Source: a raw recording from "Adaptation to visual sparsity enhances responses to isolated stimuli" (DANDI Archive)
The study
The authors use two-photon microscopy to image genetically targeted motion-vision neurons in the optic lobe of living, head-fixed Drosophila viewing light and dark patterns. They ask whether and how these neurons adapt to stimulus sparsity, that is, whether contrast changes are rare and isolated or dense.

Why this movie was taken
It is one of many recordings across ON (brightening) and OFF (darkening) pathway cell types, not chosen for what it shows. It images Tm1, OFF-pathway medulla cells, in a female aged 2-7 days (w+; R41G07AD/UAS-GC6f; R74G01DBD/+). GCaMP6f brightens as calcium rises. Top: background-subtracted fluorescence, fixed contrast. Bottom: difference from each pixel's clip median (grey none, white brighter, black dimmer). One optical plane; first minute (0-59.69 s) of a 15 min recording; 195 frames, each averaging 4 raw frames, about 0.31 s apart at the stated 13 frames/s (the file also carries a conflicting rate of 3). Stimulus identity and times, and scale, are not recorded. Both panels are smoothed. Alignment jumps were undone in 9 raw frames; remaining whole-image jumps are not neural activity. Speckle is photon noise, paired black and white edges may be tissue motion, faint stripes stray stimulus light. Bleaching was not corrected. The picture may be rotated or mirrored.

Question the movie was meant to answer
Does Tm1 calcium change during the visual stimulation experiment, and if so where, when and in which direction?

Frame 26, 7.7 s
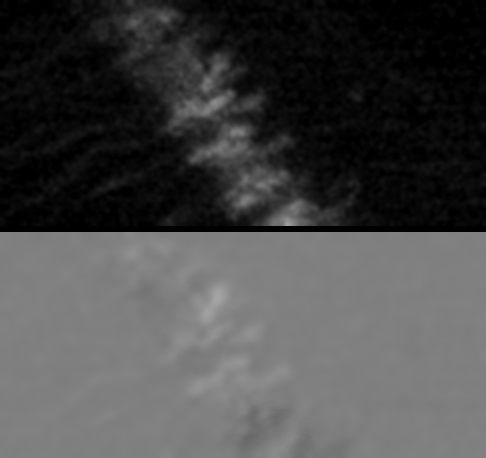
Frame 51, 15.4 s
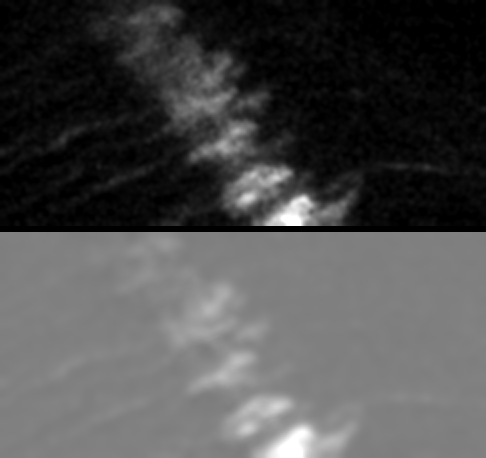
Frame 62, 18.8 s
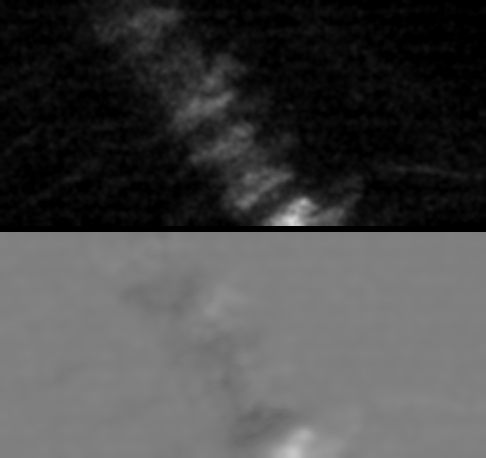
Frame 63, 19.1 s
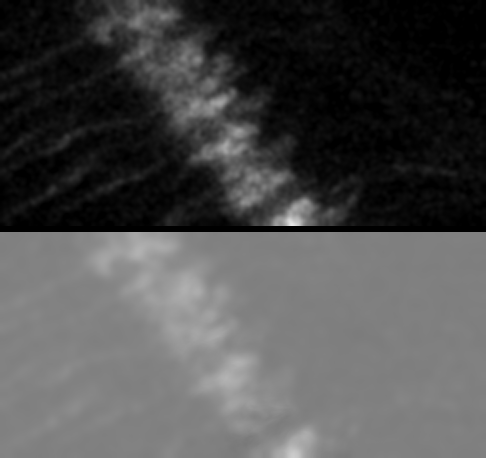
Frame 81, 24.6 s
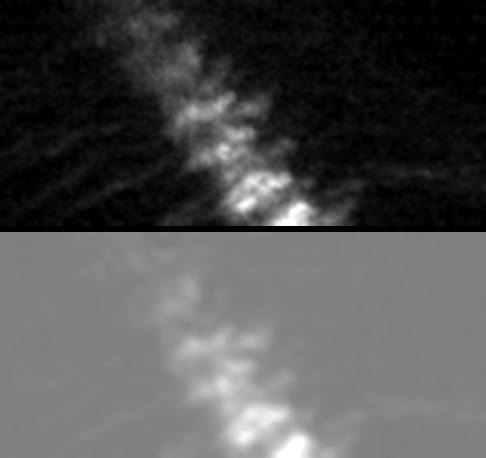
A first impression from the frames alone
Main shared calcium rises recur about every 12 s, and the 48.9 s rise does not sit well on a 6 s grid. Five one-step shared rises noted at 7.4, 19.1, 31.7, 43.7 and 56.0 s are 11.7, 12.6, 12.0 and 12.3 s apart. This regularity is stronger than the 'about 6 s or a multiple' stated in my summary. The remaining rise, at 48.9 s, comes 5.2 s after one main rise and 7.1 s before the next, so it may belong to a second event within each cycle. Troughs near 12, 37.5 and 48.6 s fall roughly mid-cycle, but the middle and lower arbors stay mostly high near 24-25 s. A two-part stimulus cycle, perhaps two pattern conditions or pattern and interval, could produce this. That is inference: five events is a small sample and the stimulus is unrecorded. If true, the cells carry a hidden trial structure in which response size could be compared between half-cycles.

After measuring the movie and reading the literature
Calcium beat reveals a 24-second stimulus cycle
In four of four Tm1 and Mi1 flies the shared calcium rises repeat about every 24 seconds in roughly 6-second steps, probably because patterns swept back and forth across the eye, so the proposed 12-second rhythm is not the true period.

What cannot be tested comes first: there is no display log and only the first minute of each recording, so every statement about the stimulus is inference.

The first reader saw shared Tm1 calcium rises about 12 s apart and one, at 48.9 s, that did not fit. Five of the six rises are strong; the one at 7.4 s is only sixteenth in size. They do not follow image movement and are visible by eye. But 12 s is not the period: the array's rate of change correlates 0.04 at 12 s, while 24.3 s is the best of all lags from 4 to 34 s (0.34, corrected p=0.012-0.024). The rise at 48.9 s is the repeat of a smaller one at 24-25 s.

The same 24.3 s lag is the best in 4 of 4 Tm1 and Mi1 flies, so a script shared between flies is far more likely than a rhythm of one fly's own. It rests on about 2.3 cycles, and in one fly largely on two big rises. Both L5 flies follow another leading pattern, although one has a marginal 24 s value.

The block has four slots of about 6.1 s. Medulla columns map visual space, so an edge sweeping across the eye should light the arbors in order. Of 36 fly-events, 22 show a significant delay in the direction expected of alternating sweeps, 2 significantly oppose it and 12 show none. Slots 2, 3 and 4 are consistent (7 of 8, 7 of 8, 8 of 8 signs); slot 1 is not (6 of 12). In the main fly only 2 of 9 support it and 1 opposes. The directions were read from the same data. A further prediction, that mirrored sweeps give constant summed times, was not significant (p=0.17 in three flies, 0.46 in four).

Contrast polarity may be the other factor. Two of 3 Tm1 flies respond most in slots 3-4, and the one Mi1 fly most in slots 1-2, as dark edges following light edges would give in OFF and ON cells. The main fly's ranges overlap.

So the reader was right that trial structure is hidden here and that 48.9 s is a different kind of event, and wrong about the period. Moving edges of both polarities at the start of a recording are an established way to select regions (PMC13211874). The source abstract already has these cells answering both polarities; its Methods could not be read. This decodes an unlabelled stimulus and adds little biology.

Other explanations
1. True 12 s two-part cycle, pattern and interval: about 0.05 as the full period. For: two events fall in each about 12 s; Mi1 has a 12 s peak. Against: absent in 3 of 3 Tm1 clips, where slots differ in size.
2. Sparse versus dense halves: about 0.05. Does not predict opposite delays in slots 3 and 4.
3. Full-field flashes or steps with different response latencies along the array: about 0.1. Slot 1 has mixed signs, which this could fit; opposite signs in slots 3 and 4 fit badly.
4. Internal rhythm or behavioural state: under 0.02; the same lag and similar clock times in four flies.
5. Motion or alignment artefact: under 0.03. Main r=0.06. But 804 has r=0.45 between changes in brightness and shift, and Mi1 had 156 raw frames realigned with shifts up to 12.7 px, so those two flies' delays carry more doubt; 695 (max shift 2.4 px) shows the same slot signs.
6. Chance choice of events on a grid: explains much of the 12 s claim and the weak 7.4 s event; not the 24.3 s repeat.

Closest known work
Nearest, opened at passages: PMC13211874. Its T4/T5 recordings always start with full-contrast ON and OFF edges moving in four directions at 20 deg/s, used for automated ROI selection. Same: a moving-edge probe before the main stimuli. Differs: another set-up, other cells, other timing. PMC8371135, opened at passages: bars of both polarities flashed 1 s on, 1 s off at shuffled positions to map receptive fields; differs: no sweeps, no 24 s block. PMC5582866 and PMC8967382 seen in search results only, not opened. What is left as new is only the 24.3 s schedule of these recordings, decoded from the cells; no new biology.

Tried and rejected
Same-time correlation between flies is near zero (-0.35 to 0.28 for derivatives): against a simple common drive, though event times differ by up to about 0.8 s between flies and background activity differs. A 6 s peak occurs in Tm1 695 and Mi1 only. Constant sum of slot 3 and 4 times: not significant, dropped as support. Unweighted delays were replaced by weighted delays with row permutation; some slot-1 and main-fly signs are unstable between the two. Significant against: 804 at 8.2 s (-0.32, p=0.001) and main at 38.3 s (+0.90, p=0.006). Mi1 slot 3 shows no direction (-0.15, +0.13). My first statement that L5 lacks the period was too strong (L5 830 block p=0.038). Checks crashed; reruns are checks.

